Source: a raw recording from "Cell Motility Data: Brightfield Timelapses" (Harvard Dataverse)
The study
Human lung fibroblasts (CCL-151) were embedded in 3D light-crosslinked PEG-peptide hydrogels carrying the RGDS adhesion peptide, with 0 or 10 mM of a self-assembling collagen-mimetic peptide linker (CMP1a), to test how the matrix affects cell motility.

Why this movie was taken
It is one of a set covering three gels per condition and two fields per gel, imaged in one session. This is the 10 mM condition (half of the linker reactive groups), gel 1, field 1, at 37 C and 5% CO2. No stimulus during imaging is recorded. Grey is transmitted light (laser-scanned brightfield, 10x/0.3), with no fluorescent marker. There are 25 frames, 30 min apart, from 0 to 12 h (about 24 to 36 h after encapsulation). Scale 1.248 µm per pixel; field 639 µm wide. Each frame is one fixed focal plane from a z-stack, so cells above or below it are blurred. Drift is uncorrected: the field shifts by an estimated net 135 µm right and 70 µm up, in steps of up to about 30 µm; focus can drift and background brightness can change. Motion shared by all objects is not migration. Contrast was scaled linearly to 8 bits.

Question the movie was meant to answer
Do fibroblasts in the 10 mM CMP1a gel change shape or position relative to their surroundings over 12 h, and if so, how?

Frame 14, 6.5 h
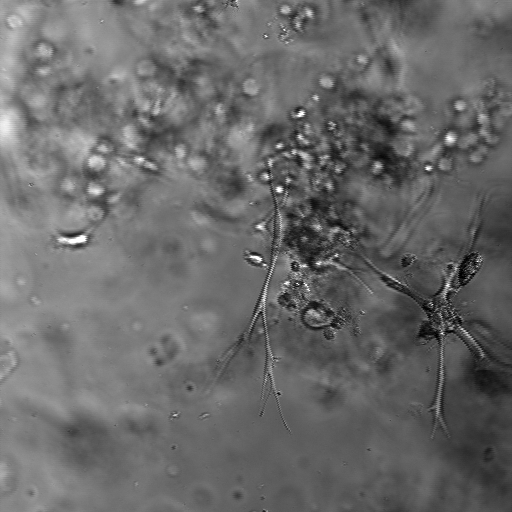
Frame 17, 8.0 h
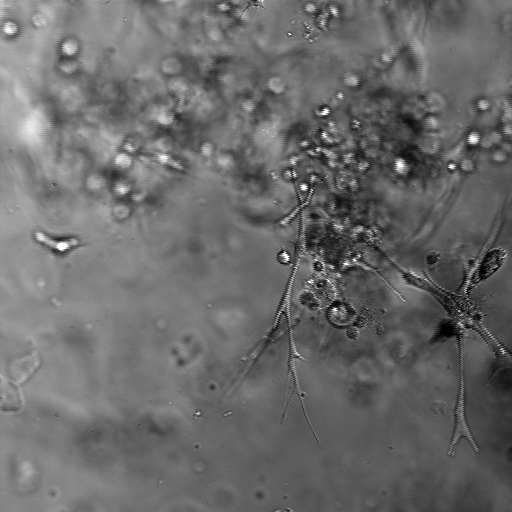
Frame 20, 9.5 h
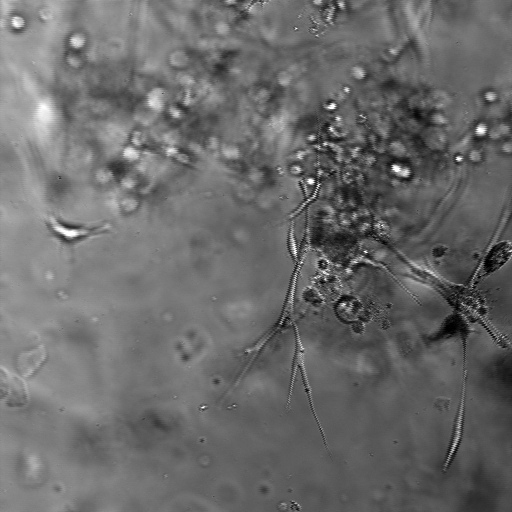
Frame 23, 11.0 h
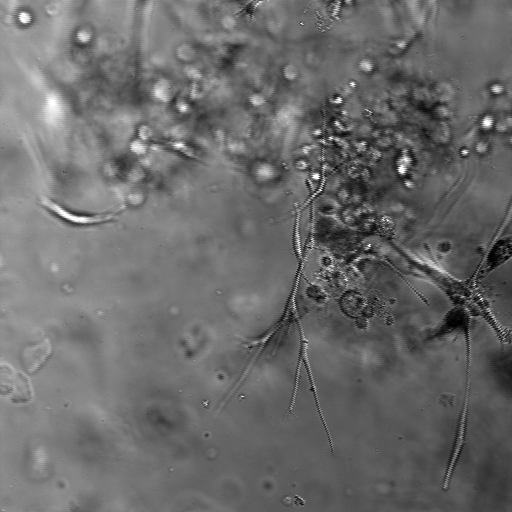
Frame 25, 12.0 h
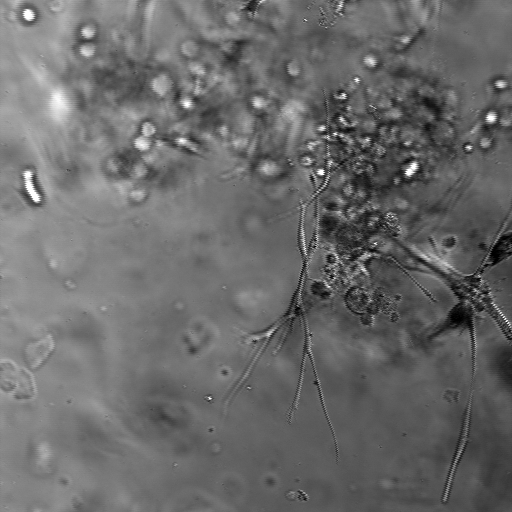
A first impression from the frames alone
The thick outer arm may be a second, spindle-shaped cell leaving the star along a thin trailing strand. Seen: the arm thins near the body and thickens distally from about 9.0 h. The swelling moves outward by 11.0 h, leaving a thin link to the body, and the tip then runs ahead. Inference: a thick outer part with a thin tail looks more like a migrating spindle cell than a uniform process. If so, the granular mass at 0 h was a clump that is dispersing, and the apparent 240 µm arm is partly another cell's travel. Nuclear movement into the arm, or cytoplasmic flow, would look similar.

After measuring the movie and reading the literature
Arm end may be a cell leaving a clump
The thick outer part of one arm of a star-shaped fibroblast body moves away while its link to the body fades but is not seen to break, and because three similar arms in three of five sister movies did come free, it may well be one cell leaving a clump by ordinary fibroblast migration.

The tests that would settle this cannot be run here: there are no labels or other z-planes, and the movie ends at 12 h with the link not seen to break. One control also went against the reading, as described below.

What is seen: the star-shaped body starts as a granular mass with rounded bodies attached and sends out thick streams. One grows down into clear gel and ends in a fork. The fork's palm widens in frames 17-18, the right prong is lost by frame 19, and a spindle up to 18 µm wide remains. After registration on nearby debris, the thinnest zone of the arm moves outward at 15.0 +/- 2.3 µm/h and the tip at 19.7 +/- 1.9. The rear of the thick part moves outward at every threshold tried, at 9.5 to 15.9 µm/h; its length is roughly steady at low thresholds but grows at high ones. The link fades to contrast 14 at 12 h, against a background 90th percentile of 13.

That fading is weaker evidence than it looks. In 10 mM gel 2, an arm not seen to release also faded to 16 by frame 25, against 11 for the neighbouring arm that did release. Shared optics, such as a link leaving the single focal plane, could contribute.

The best support comes from sister movies. Three arms came free in 3 of 5 movies: in 0 mM gel 3 a forked arm loses its fork, thickens, hangs on by a tail and is free at frame 22; in 10 mM gel 2 one is free by frame 25; in 10 mM gel 3 one moves away from a clump it lay against at about frames 9-13. No release was noticed in the other two movies in 16 frames each. Spindle-shaped bodies can thus leave clumps in these gels; that they are whole cells is inferred.

I therefore infer, at about 60%, that this one arm is a fibroblast late in leaving a clump. A single cell moving its contents outward is the main rival (25%): the part next to the body thickens again, which the first reader named as a refuter. A second process following the first would look the same. Cause and mechanism are untested.

The behaviour is ordinary. Single fibroblasts in RGD-bearing, degradable PEG gels are reported to extend, attach, move the body and release the rear (PMC3857815). What is left as new is departure from a clump, a new case of a known kind. The source paper was not readable. The practical point: a long arm at one time point may include another cell, inflating process length.

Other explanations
1. One cell whose cytoplasm or nucleus shifts into its longest arm (about 25%). For: the link is not seen to break, the inner part thickens again (the first reader's own refuter), and the thick part lengthens at thresholds 50-60. Against: the thinnest zone moves outward rather than filling.

2. Shedding of a fragment without a nucleus (about 7%). For: no nucleus is visible in any released body. Against: released bodies in sister movies keep moving and changing shape for hours, though such fragments can also crawl (established knowledge).

3. Fork collapse alone, the lost prong's contents bunching and then spreading to the tip (about 5% as the whole story). For: the swelling appears when the prong disappears, so it probably explains the start. Against: it does not by itself explain the moving thin zone.

4. Focus or projection artefact (about 3%). This is one focal plane: a link tilting out of plane would fade without thinning. Against it as the whole cause: the debris and the segments on both sides of the link stay sharp. It cannot create the outward motion relative to the debris.

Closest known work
Nearest: PMC3857815 (opened by keyword passages). Human dermal fibroblasts in MMP-degradable, RGD-bearing PEG-norbornene gels are multipolar and migrate by front extension, attachment, cell body movement and rear release. Same migration mode, similar gel. What is left as new: departure from a clump, since that study excluded cells that interacted. This is a small extension.

PMC6342997 (opened by passages): cancer cells migrate along long fibroblast protrusions in collagen. Related to one cell using another's strand; differs in having two cell types and natural collagen.

PMC13306593 (opened by passages): same group, related gels, but breast cancer cells forming clusters with little migration.

da Rocha-Azevedo and Grinnell 2013: seen only as a citation in PMC13306593 (fibroblast clustering against migration on collagen); a lead, not read.

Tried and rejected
Rejected as evidence: link fading as proof of separation, because an arm not seen to release fades as much; constant length, because it depends on the threshold. Edge widths are too noisy below about 5 µm. The control on gel 2 used hand-read paths and is imperfect: it gave a minimum of 16 on the clearly visible right arm at frame 18, so it can miss the arm. Drift as the cause was rejected by registration to debris. Jagged edges are a scan offset. A dose effect was not pursued: releases occur at 0 and 10 mM and numbers are too small. Nuclear position and cell volume were not testable.

